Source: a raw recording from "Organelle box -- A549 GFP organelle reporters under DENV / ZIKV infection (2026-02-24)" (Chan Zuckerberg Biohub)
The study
Live A549 human lung adenocarcinoma cells, each well carrying one GFP-tagged organelle marker (MAP4, TOMM70, VPS35, ATG101, RAB11A or PEX3), were imaged in 3D on a spinning-disk confocal in two uninfected wells, one dengue-infected well and one Zika-infected well per marker.

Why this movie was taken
It is one of 9 fields from the dengue well C6 with the PEX3 marker; matching fields cover Zika (D6) and uninfected controls (A6, B6). It belongs to a systematic collection and was not chosen for what it shows. Left: GFP-PEX3, marking peroxisomes, as a maximum projection that may not span the whole cell depth, gamma 0.7, fixed contrast; the brightest parts can saturate. Right: label-free phase of the same field, one plane, reconstructed from brightfield. There are only 4 frames, at 0, 6, 12 and 18 h after the first; filming began a few hours after virus was added, dose not given. Scale 0.352 µm per pixel, about 210 µm per panel. No channel shows which cells are infected, and cells can move, divide or detach between frames. Bleaching, drift and focus are uncorrected. Fields of one well may overlap and are not independent replicates.

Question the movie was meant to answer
Do the amount, brightness or distribution of peroxisomes, or the shape and number of cells, change over 18 h in a dengue-exposed well, and does any change differ from control fields?

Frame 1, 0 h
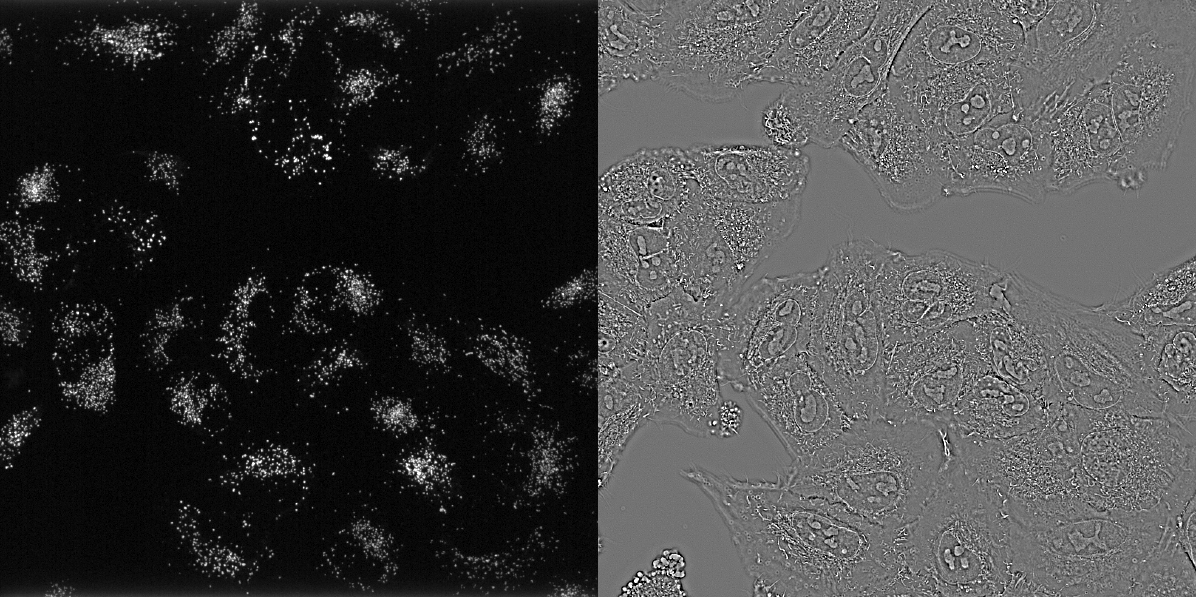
These A549 lung epithelial cells carry GFP-PEX3, a peroxisomal membrane protein that docks PEX19 as it delivers newly made membrane proteins. Peroxisomes break down very-long-chain fatty acids and peroxide, help make ether lipids, and carry some of the antiviral adaptor MAVS. Cells balance growth and division of these organelles against pexophagy and position them along microtubules. Dengue replicates on remodelled ER membranes. In other work dengue and Zika capsids bound PEX19 and peroxisomes were lost, although Zika capsid still depleted them when it could not bind PEX19 [PMC8874546]. The experiment asks whether loss happens here over 18 h.

A few hours after virus addition, most cells still hold an abundant peroxisome population, seen as scores to hundreds of separate puncta. These gather beside or around dark nuclear areas, often on one side, probably where microtubules converge. A few cells instead hold sparser, larger, brighter puncta, which could reflect differences in expression, peroxisome division or cell state; infection cannot be assigned. In phase, most cells are flat and joined in islands, with clear nucleoli and thin spread edges facing open substrate, about a fifth of the field. A few compact, blebbed bodies are probably dying cells or their remains, but uninfected fields hold similar ones at this time, so they need not be virus-induced. This variation between cells is the baseline for later changes.

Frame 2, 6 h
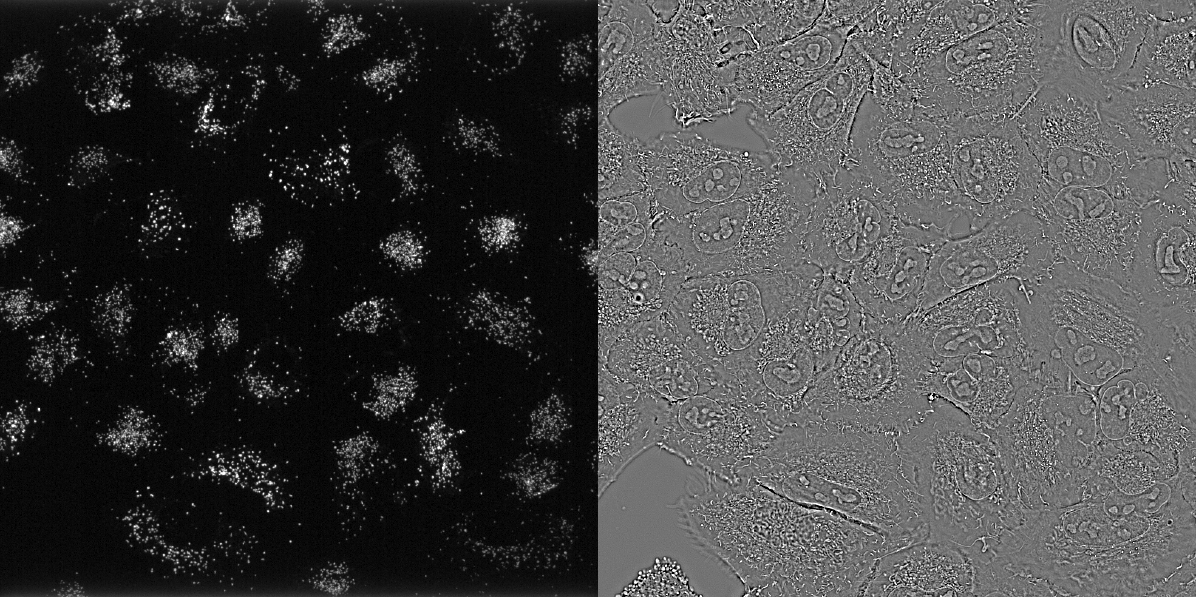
The A549 cells have closed most of the open ground between their islands, from about a fifth of the field to under a twentieth, so the monolayer is still spreading and shows no sign of collapse. The islands now meet in a nearly continuous sheet, with one main gap left near each end of its left side. Migration and spreading explain this, probably with some division: more cells occupy the former gap, and some small neighbouring cells could be recent daughters, but no mitosis was caught. Several nuclei are now notched or lobed, with granular cytoplasm pressed into the hollow, a shape that was rarer at 0 h.

The cells have kept their peroxisomes. Nearly every one still carries many distinct GFP-PEX3 puncta; the field's total signal is level and individual puncta are only slightly dimmer, so there is no wholesale pexophagy or loss of the marker. To the eye, more cells hold a compact cluster beside the nucleus, where crescents were common before. Crowding or dynein-driven transport along microtubules could do this, and it need not reflect dengue. Cells with sparse, large puncta persist, suggesting a fairly stable cell state. One blebbed body remains at the lower edge, while the others are no longer seen, probably detached or displaced.

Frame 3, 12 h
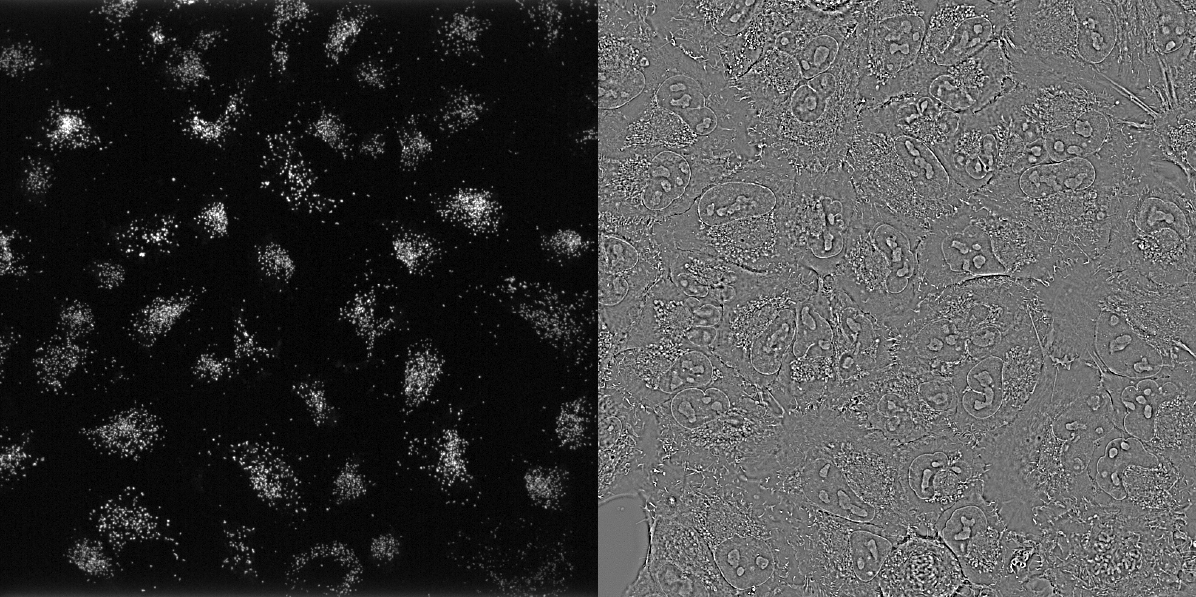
The A549 sheet has kept growing toward confluence: cells have sealed the upper of the two gaps and left only a small opening of about one hundredth of the field. Many nuclei are now indented or split into lobes. In these cells the peroxisomes sit with other granular organelles inside the hollow, probably the centrosomal region where dynein gathers organelles, and crowding could press that zone into the nucleus. Some closely paired outlines are lobes of one nucleus, so they cannot be counted as new daughters, although more cells are packed into the sheet and division probably contributes. One cell at the lower edge has rounded up, with a thick, dark rim, no visible nucleolus, and its peroxisomes in an arc around a coarse centre that excludes them. It could be entering mitosis, since a spindle region excludes organelles, but early detachment or death would look similar. The large blebbed body near the lower-left edge is gone, and a small dark, ragged fragment lies near the rounded cell.

Peroxisomes remain abundant, with no population-wide loss of GFP-PEX3. Compact clusters beside nuclei persist alongside loose, scattered arrays. Two cells with sparse, large puncta probably persist from 6 h, their organelles rearranged. Balanced biogenesis and turnover could explain this, but a loss limited to a few infected cells could be hidden.

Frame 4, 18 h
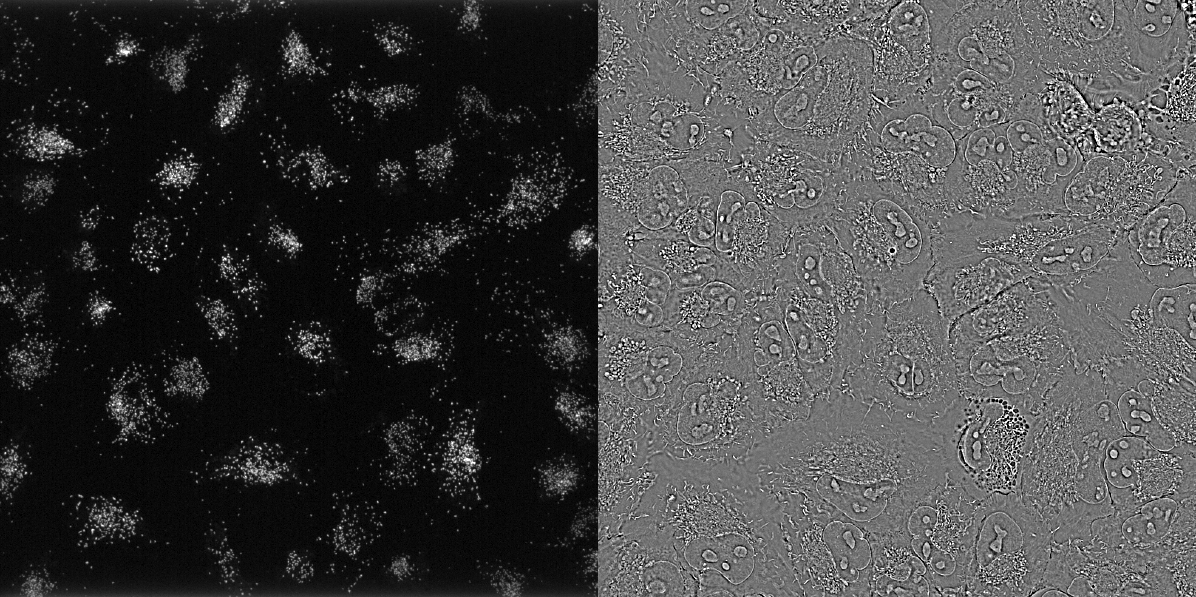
The A549 cells have completed their sheet, closing the last opening, so growth and spreading still outweigh cell loss. The rounded cell at the lower edge is no longer there, and flat cells with clear nuclei occupy that area. Division followed by respreading would fit, but detachment remains possible. Nuclei across the sheet are lobed or kidney-shaped, their hollows filled by granular cytoplasm and the peroxisome cluster. Uninfected sheets of similar density develop the same shape, so crowding explains it at least as well as viral membranes.

A few cells depart from the flat form. One, in the lower half, has contracted and filled its cytoplasm and rim with round bodies up to about a micrometre across. They contrast oppositely to the dense nucleoli, so they are probably fluid vacuoles, a sign of stress. It keeps its nucleus and many peroxisomes, dimmer than its neighbour's. A cell at the right edge has some similar vacuoles. Near it, two adjoining compact, granular cells with dim, scattered puncta could be dying or newly divided; uninfected fields also contain such pairs.

Elsewhere peroxisomes stay abundant. One cell with sparse, large puncta now holds them in a ring, probably rearranged by transport or cell movement. This field shows no population-wide loss of GFP-PEX3, though puncta are about an eighth dimmer than at 0 h, a decline also found without virus that bleaching could explain. Selective loss in infected cells remains untested.

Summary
A549 cells balance peroxisome growth, division and pexophagy, and place these organelles along microtubules. In this dengue-exposed well, that balance held across the population. At 0 h, cells formed islands with about a fifth of the field open, and most carried many GFP-PEX3 puncta beside or around the nucleus. By 6 h, spreading and migration had nearly joined the islands. At 12 h, only a small gap remained, and many nuclei were notched or lobed, with peroxisomes and other organelles gathered in the hollow. One cell had rounded, with peroxisomes in an arc around a centre that excluded them. By 18 h, the sheet was closed and flat cells occupied that site, so the cell may have divided or detached. Peroxisomes stayed abundant throughout, while their arrangement varied between compact clusters, loose arrays and arcs, probably with transport, crowding and cell shape. At 18 h one contracted cell was full of small vacuoles, and a compact pair may be dying or newly divided. Dengue can remodel ER and, in other work, reduce peroxisomes, but no frame shows which cells were infected.

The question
This movie answers the question partly. Total GFP-PEX3 signal hardly changed from 0 to 18 h (about +2%), and resolvable puncta rose by about 9%. Visible nuclei rose from roughly 40 to 55 by eye, so signal per cell probably fell somewhat. Puncta dimmed by about an eighth. In four uninfected fields (two each from A6 and B6), puncta dimmed by about 2 to 20% and signal per peroxisome cluster, a rough stand-in for signal per cell, also fell. Total signal there rose by about 24 to 47%, but those fields began with more open ground. At similar coverage, this field's total signal is about the same as theirs. A second dengue field also held steady (about -5%) and ended lower, so a modest well difference cannot be excluded; fields of one well are not independent. Clusters look more common after 0 h, but simple packing measures did not resolve a change, and they separate compact from loose arrays poorly. Lobed nuclei, rounded cells and compact pairs also occur without virus. No clear dengue effect on amount, brightness or cell form emerges. Projection depth, focus and bleaching could hide modest changes, and loss confined to infected cells could be missed.

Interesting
1. Cells with sparse, large puncta appear in similar places from 0 to 12 h; at 18 h, one ring-like array remains, while puncta near the other site look finer and dimmer. This could mean a slowly reversible low-fission state. Uninfected fields also hold such cells, so it is probably not viral. Confidence is moderate for the cell type, low for reversal. Frequent tracking with PEX11B and DRP1 perturbation would test it.

2. Many nuclei become lobed or kidney-shaped as the sheet closes, each hollow filled by granular cytoplasm and peroxisomes. In other work, West Nile and Zika replication vesicles gather at the microtubule-organising centre on one side of the nucleus in A549 cells [PMC13288479], so this could be mistaken for infection. The uninfected A6 fields show the same shape at 18 h and mostly oval nuclei at 0 h. I am fairly sure that it needs no virus; crowding is my guess for the cause. Measuring nuclear shape against density, with NS3 or double-stranded RNA staining, would show whether dengue adds to it.

3. The contracted, vacuole-filled cell at 18 h still has a nucleus and many puncta inside its outline, dimmer than its neighbour's. Peroxisomes may therefore outlast early loss of cell shape. No equally vacuolated cell was noticed in the 18 h control frames checked, but one or two cells prove nothing. Confidence is low to moderate. A death dye, fluid-phase and ER markers and catalase staining, imaged every few minutes, would establish the order and the source of the vacuoles.

